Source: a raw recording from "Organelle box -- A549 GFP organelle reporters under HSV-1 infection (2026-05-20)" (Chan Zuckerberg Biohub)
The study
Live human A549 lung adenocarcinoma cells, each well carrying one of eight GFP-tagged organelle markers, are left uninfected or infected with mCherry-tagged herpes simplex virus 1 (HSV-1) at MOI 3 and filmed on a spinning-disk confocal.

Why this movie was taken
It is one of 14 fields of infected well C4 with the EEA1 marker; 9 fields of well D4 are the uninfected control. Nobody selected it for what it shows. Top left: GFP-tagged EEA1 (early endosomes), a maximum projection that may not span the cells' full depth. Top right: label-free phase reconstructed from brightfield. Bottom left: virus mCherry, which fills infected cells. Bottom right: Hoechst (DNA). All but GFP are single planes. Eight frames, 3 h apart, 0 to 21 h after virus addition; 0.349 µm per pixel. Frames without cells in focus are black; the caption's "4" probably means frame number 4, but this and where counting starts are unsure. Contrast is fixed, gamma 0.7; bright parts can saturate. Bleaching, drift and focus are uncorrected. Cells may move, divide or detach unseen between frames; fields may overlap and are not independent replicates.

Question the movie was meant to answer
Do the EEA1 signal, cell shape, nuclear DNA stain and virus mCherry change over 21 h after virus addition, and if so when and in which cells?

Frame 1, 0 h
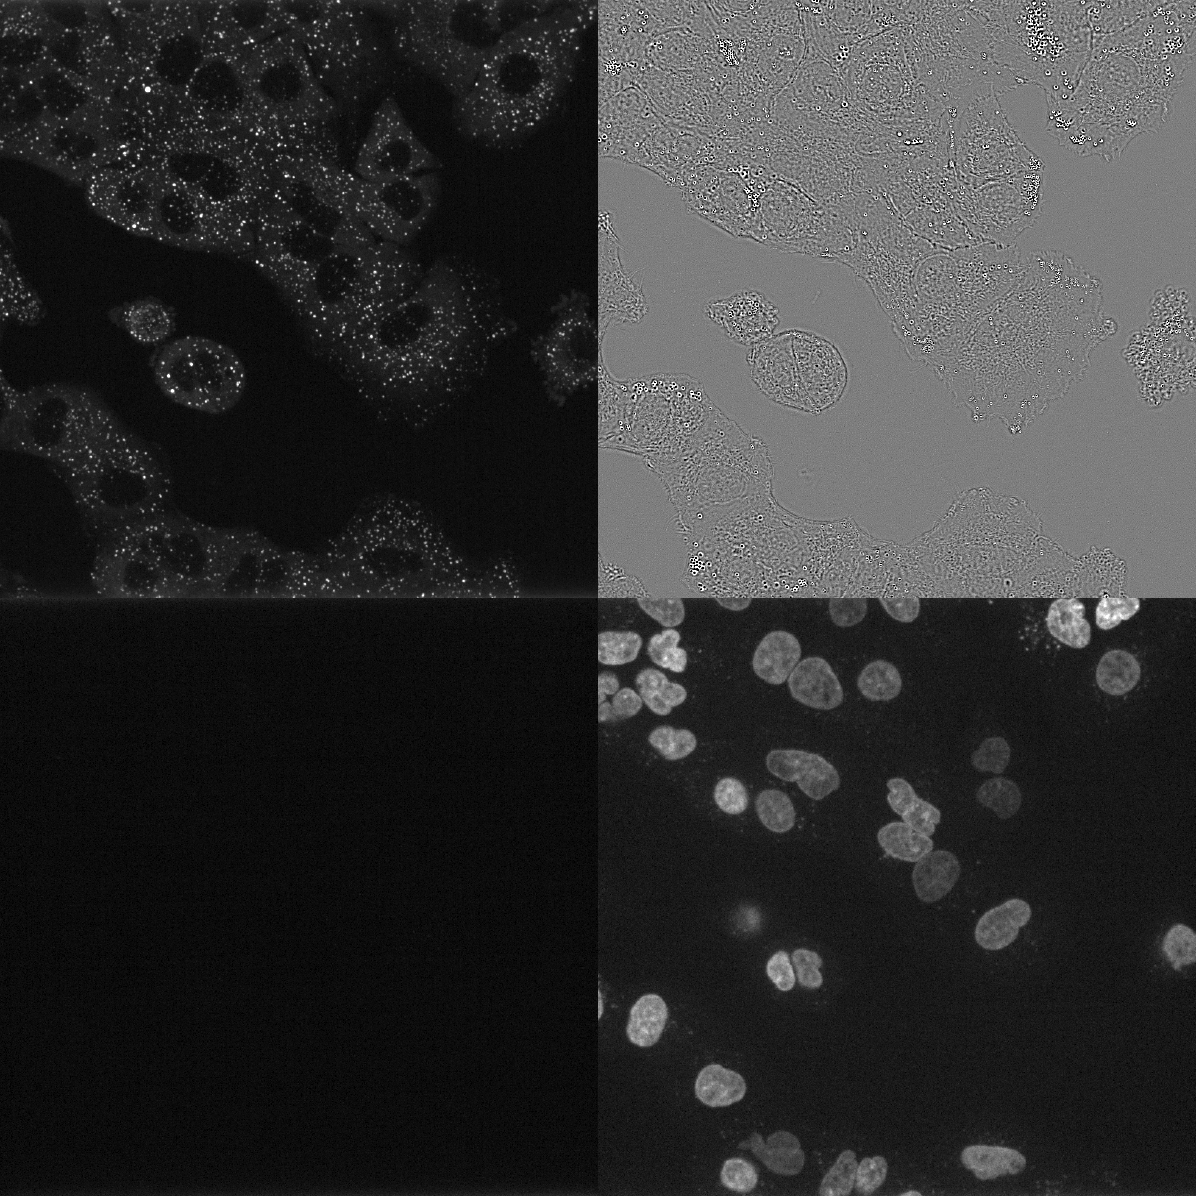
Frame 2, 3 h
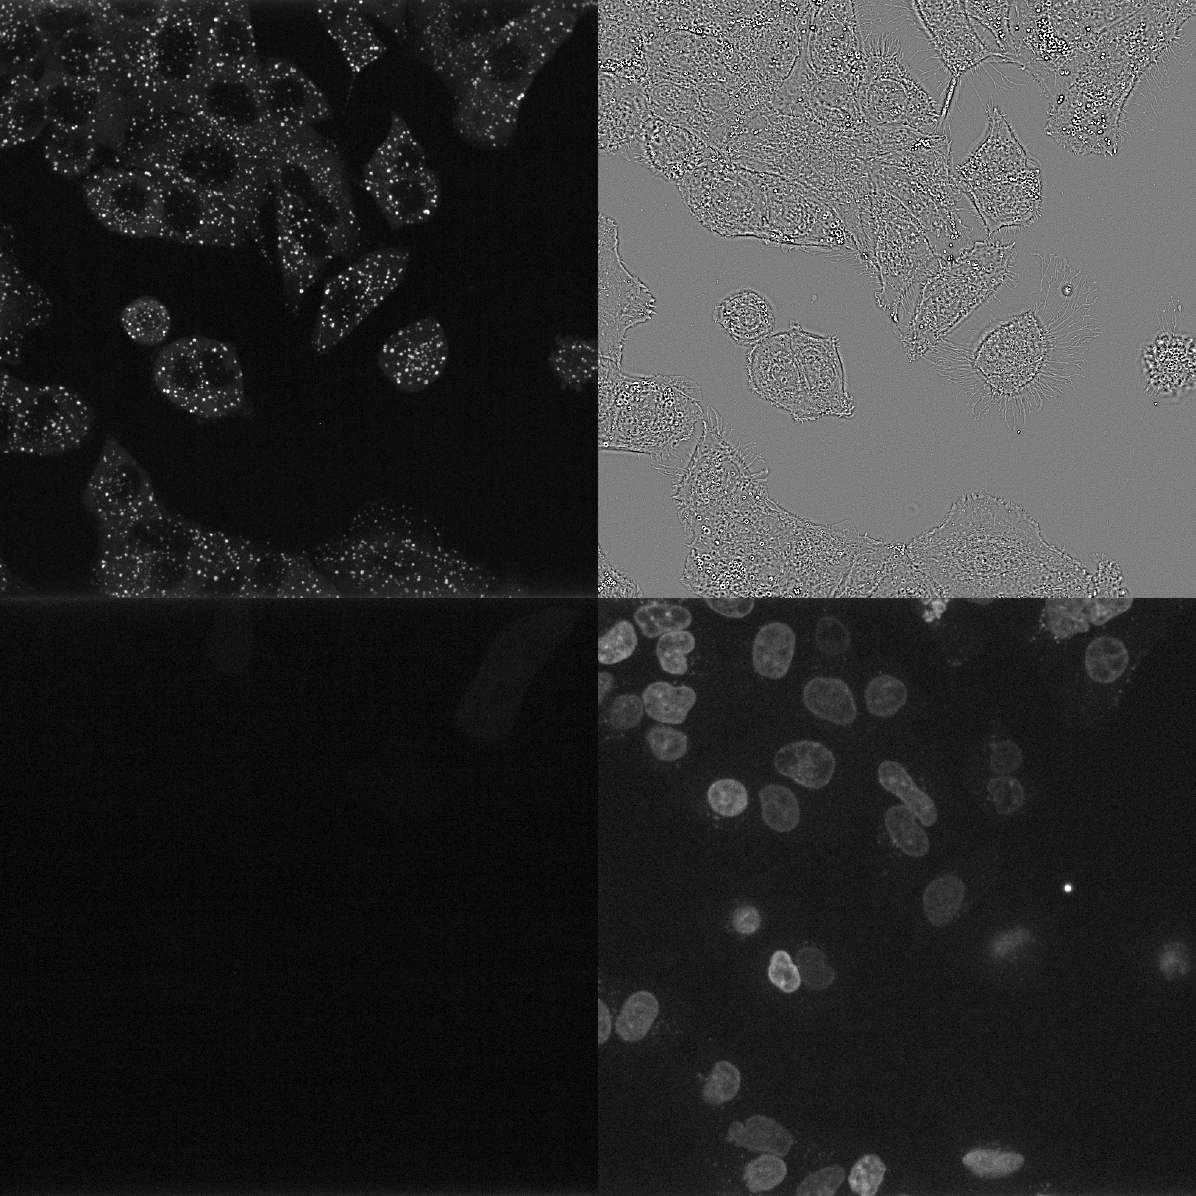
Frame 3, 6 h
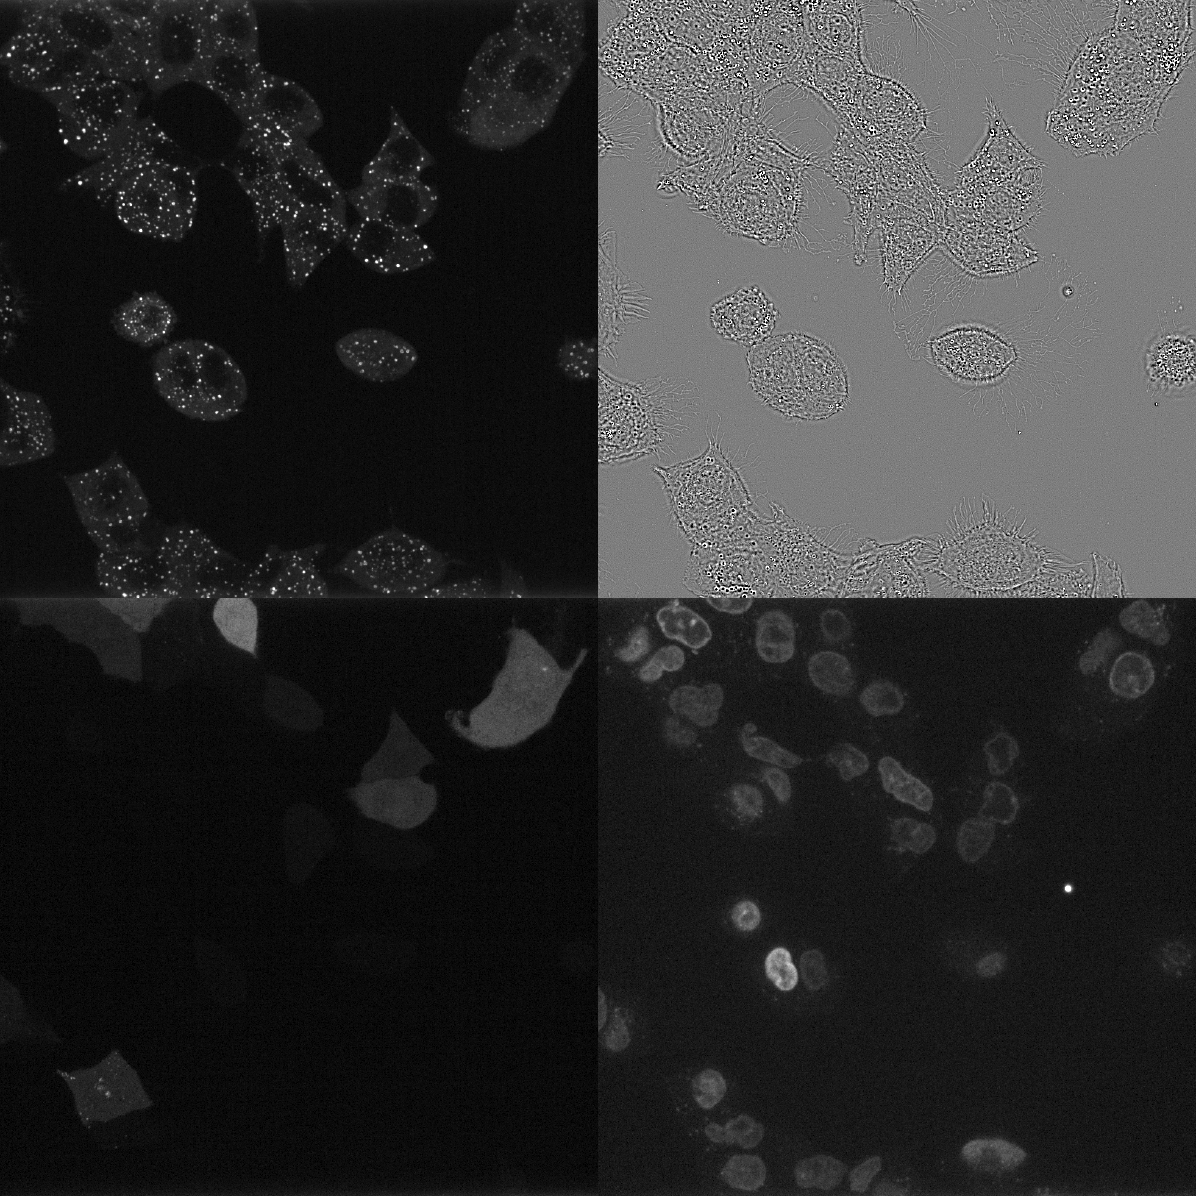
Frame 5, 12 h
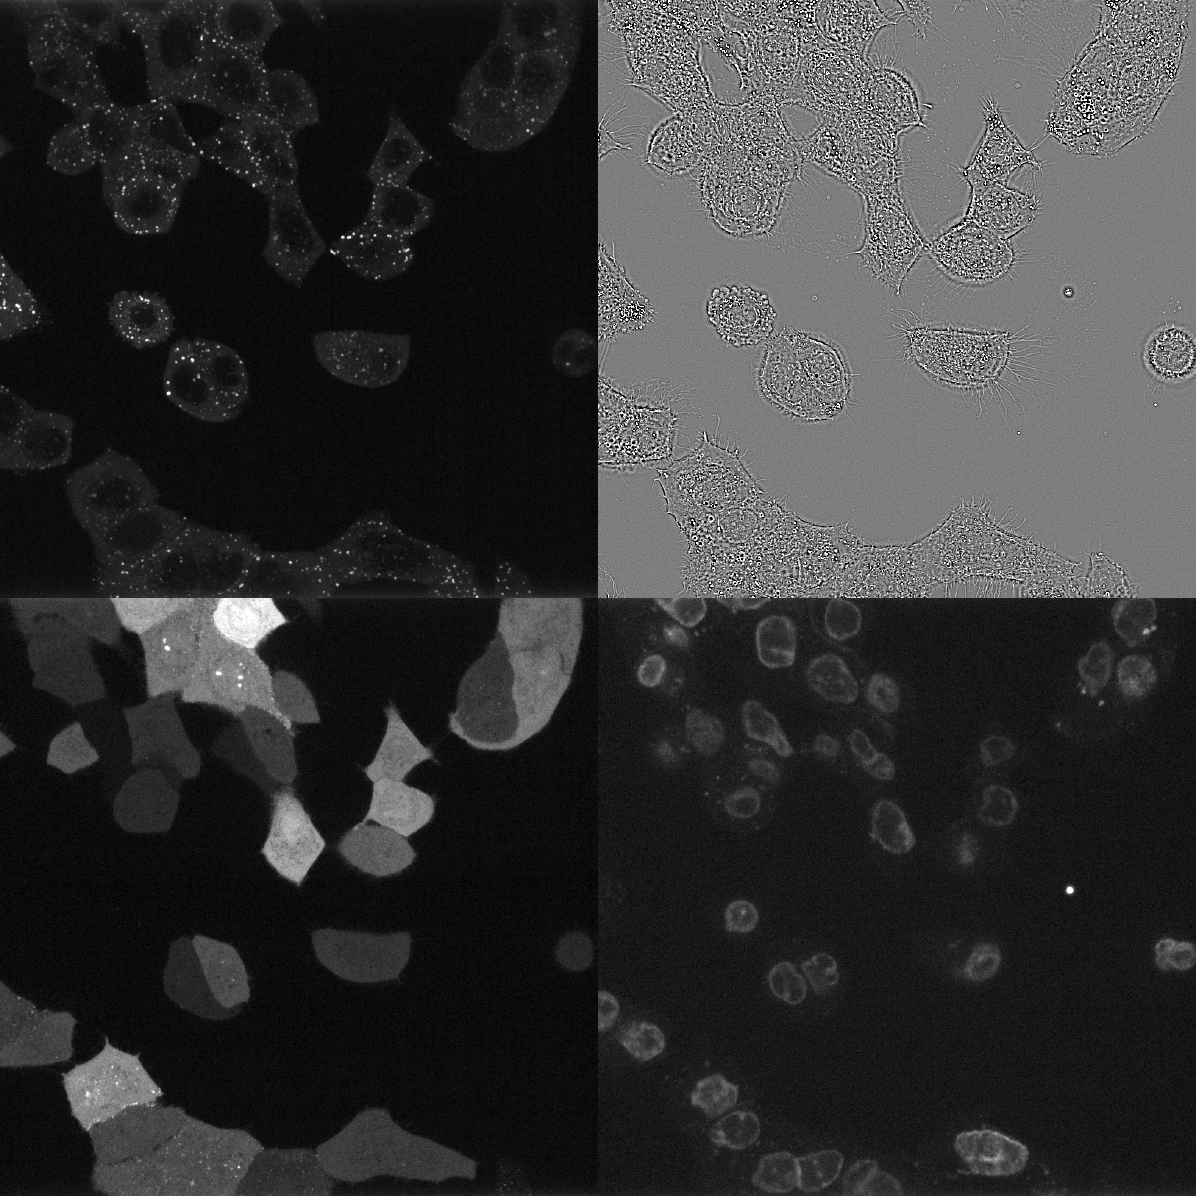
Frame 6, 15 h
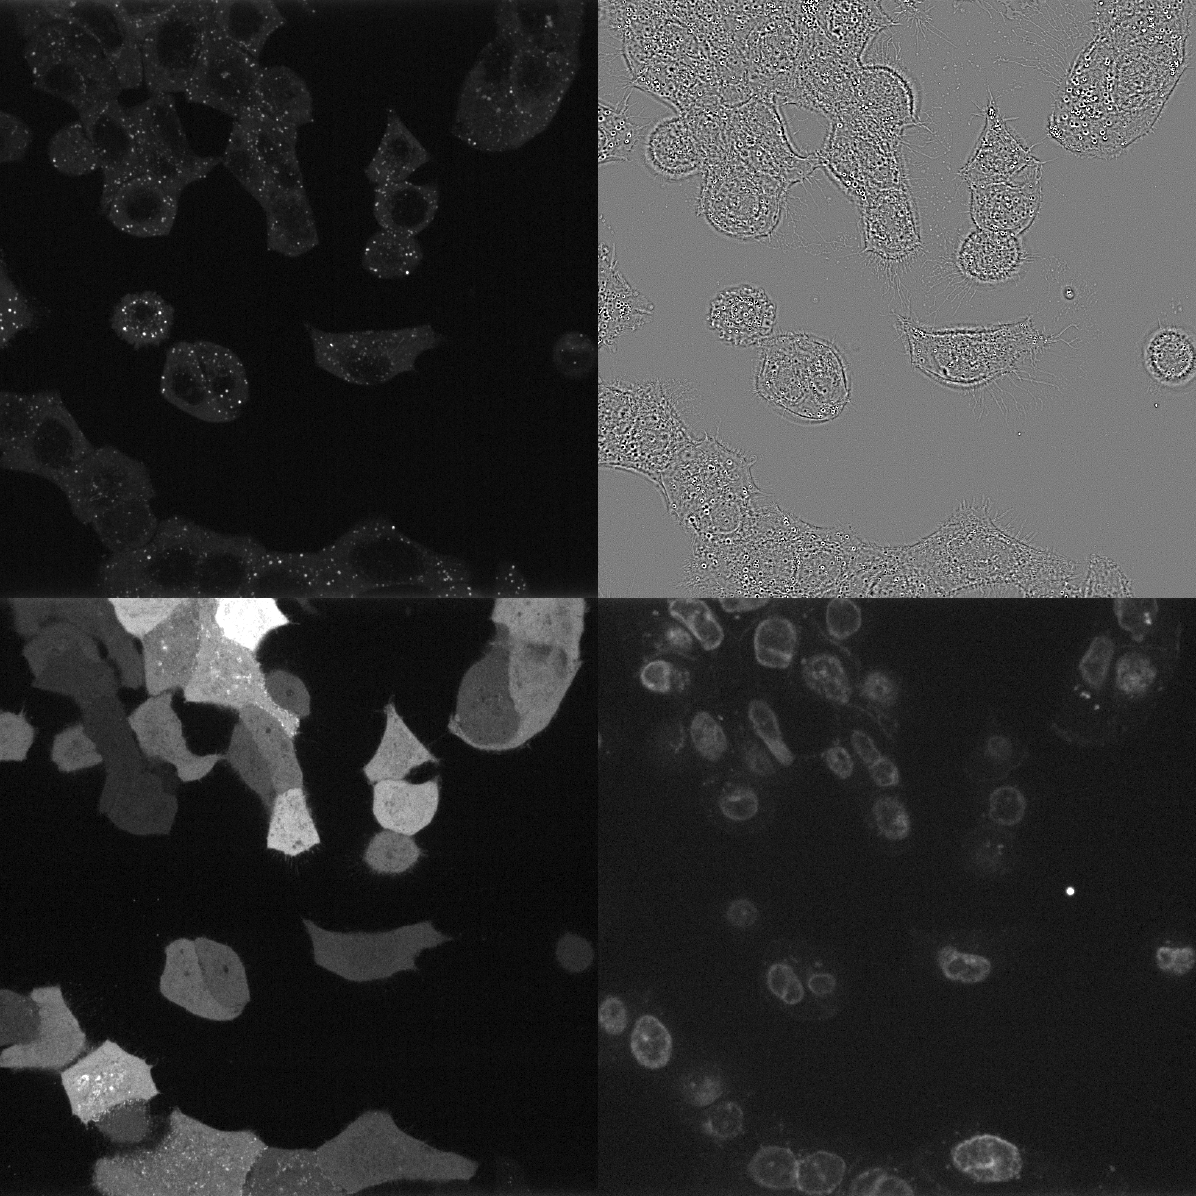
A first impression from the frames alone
Near-synchronous collapse of spread cells before most show the viral reporter. Seen: by 3 h spread margins have retracted, leaving fibres, and cell cover falls from 55% to 44%, then 35% at 6 h. Only two cells clearly express mCherry at 3 h. Per the notes, uninfected control fields do not collapse. Later mCherry onset is staggered over many hours, but the collapse is nearly simultaneous, so it does not follow reporter timing. Inference: the cause may be virion binding or entry signalling (RhoA/integrin), tegument proteins, immediate-early expression below detection, or an inoculum or medium effect. Late cytopathic rounding is a poor fit because several cells re-spread by 12 h.

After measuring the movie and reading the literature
Herpes-infected cells shrink before the viral reporter shows
In all four filmed fields of one herpes-infected well, spread lung cells pulled in their edges by 6 hours, mostly before red viral fluorescence was detectable, while two fields of an uninfected well spread further; the cause is untested.

What cannot be decided comes first. There is no virus-free or inactivated inoculum, no per-cell tracking, and only one infected and one uninfected well, so the cause is untested.

What is seen is retraction. In the main field EEA1-defined cell cover falls from 57% at 0 h to 46% at 3 h and 36% at 6 h; 39% of pixels first occupied by cells are bare at 6 h and only 2% are newly covered. Phase shows radial fibres spanning the footprint the broad leading cell left behind; that cell shrank to about a fifth of its area. GFP is a projection that may miss thin margins, and phase cover falls less, so the size may be overstated, but fibres are not a projection effect.

It repeats in 4 of 4 infected fields, which lose 21-40% by 6 h, and in 0 of 2 opened control fields, which lose at most about 4% and spread. At 3 h the contrast is weaker: two infected fields lose 10%, while an unopened control-like movie lost 11% and recovered.

Retraction mostly precedes visible reporter. Of 24 blocks that lost over a fifth of their cell pixels by 3 h in three infected fields, 20 were reporter-negative at 3 h and only 3 remained so at 6 h. The gap cell is at noise at 3 h and bright at 12 h.

Near-synchrony is not supported: retraction is spread over 0-9 h. Independence from the reporter is undecided. Places that retract by 3 h have more mCherry at 6 h in 3 of 3 fields at the lowest threshold, but in only 1 of 3 at higher thresholds, and 0-6 h loss shows no link. Thickness in a single-plane mCherry image, or easier infection of loose cells, could also make the link. Re-spreading is slight.

The simplest account is ordinary early cytopathic contraction with reporter lag, about 57%. Reporter onset is known to vary by over 3 h between cells, and HSV-1 alters actin or small-GTPase activity by 6 h. The nearest live-imaging paper saw HSV-1 cytopathic change from 8-10 h and did not sample 3-6 h; another ties rounding in fibroblasts to late translation. An inoculum effect and entry signalling remain open. A few C4_15 cells contract yet stay near reporter-negative to 15-18 h. Mock and UV-inactivated inoculum, filmed every five minutes with single-cell tracking, would decide.

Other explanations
1. Inoculum, medium or well effect, about 18%. For: one well each, mock treatment of D4 not recorded; 84% of cell area in C4_2 is still reporter-negative at 6 h while it retracts. Against: staggered over 0-9 h and graded between fields of the same well.
2. Virion binding or entry signalling (integrin/RhoA) without viral gene expression, about 16%. For: 20 of 24 strongly retracting blocks reporter-negative at 3 h; some cells near negative for 15-18 h. Against: staggered rather than immediate. Local virus dose could mimic any grading.
3. Paracrine signal from first infected cells, about 5%. Would explain local correlation and negative contracting cells; no direct evidence.
4. Reverse causation: loose or rounded cells are infected more easily, or cross the single-plane mCherry threshold sooner. Unlikely as cause of collapse (about 3%), but a serious alternative for the local correlation.
5. Focus, projection, bleaching or masking, about 1% as the whole effect: phase fibres and control behaviour exclude it, though projection may inflate the size.

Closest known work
NEAREST: PMC6249643 (opened, passages): live label-free imaging; HSV-1-GFP (CMV promoter, MOI 10) in HeLa shows CPE from 8-10 h and no volume oscillation. Same: infected-cell morphology with a fluorescent virus. Differs: HSV-1 sampled at 0 and 8-16 h, so nothing at 3-6 h. Left as possibly new: spread-area loss in A549 at 3-6 h, before detectable reporter.
PMC5671993 (opened, passages): CMV-mCherry HSV-1, MOI 5, Vero; reporter onset differs by more than 3 h between cells. Passages read do not report shape.
PMC13431605 (opened, passages): US3-dependent F-actin rise at 6 h, loss at 12-24 h; no live cell area.
PMC10385634 (opened, passages): ICP4-associated Rap1b, CDC42/RAC1/cofilin remodelling, Rap1b activated at 6 h.
PMC8500954 (opened, passages): active RhoA doubled and stress fibres raised in trabecular cells; RhoA assayed at 12 h, MOI 1.
PMC10317221 (opened, passages): rounding is classical HSV-1 CPE; in fibroblasts linked to vhs-VP22 and late translation, which counts against purely early rounding there.
PMC5676043 (opened, passages): motility, density and cell cycle predict HSV-1 expression, a confounder for the local correlation.
PMC9262197 (opened, passages): U2OS at MOI 3, 6 h, early-stage cells already show microtubule and Golgi changes.

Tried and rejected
Results against my reading: the block correlation of 0-3 h loss with 6 h mCherry is not significant at >6 or >10 grey in 2 of 3 fields. My earlier permutation p-values used overlapping windows and ignored spatial autocorrelation; non-overlapping windows with a shift null give p 0.014-0.042, where 0.014 is the smallest this null can give. The 0-6 h loss shows no link. Control-like other7 has as many strongly losing blocks at 3 h as C4_2 (6 of 31 against 5 of 25).
Methods dropped: Hoechst nuclear area (focus, fading); phase texture in near-confluent D4_3 and EEA1 background there after 12 h; C4_7 at 3 h (out of focus); component tracking in islands, so no per-cell onset curve. other7 could not be viewed with the viewer, only by script.

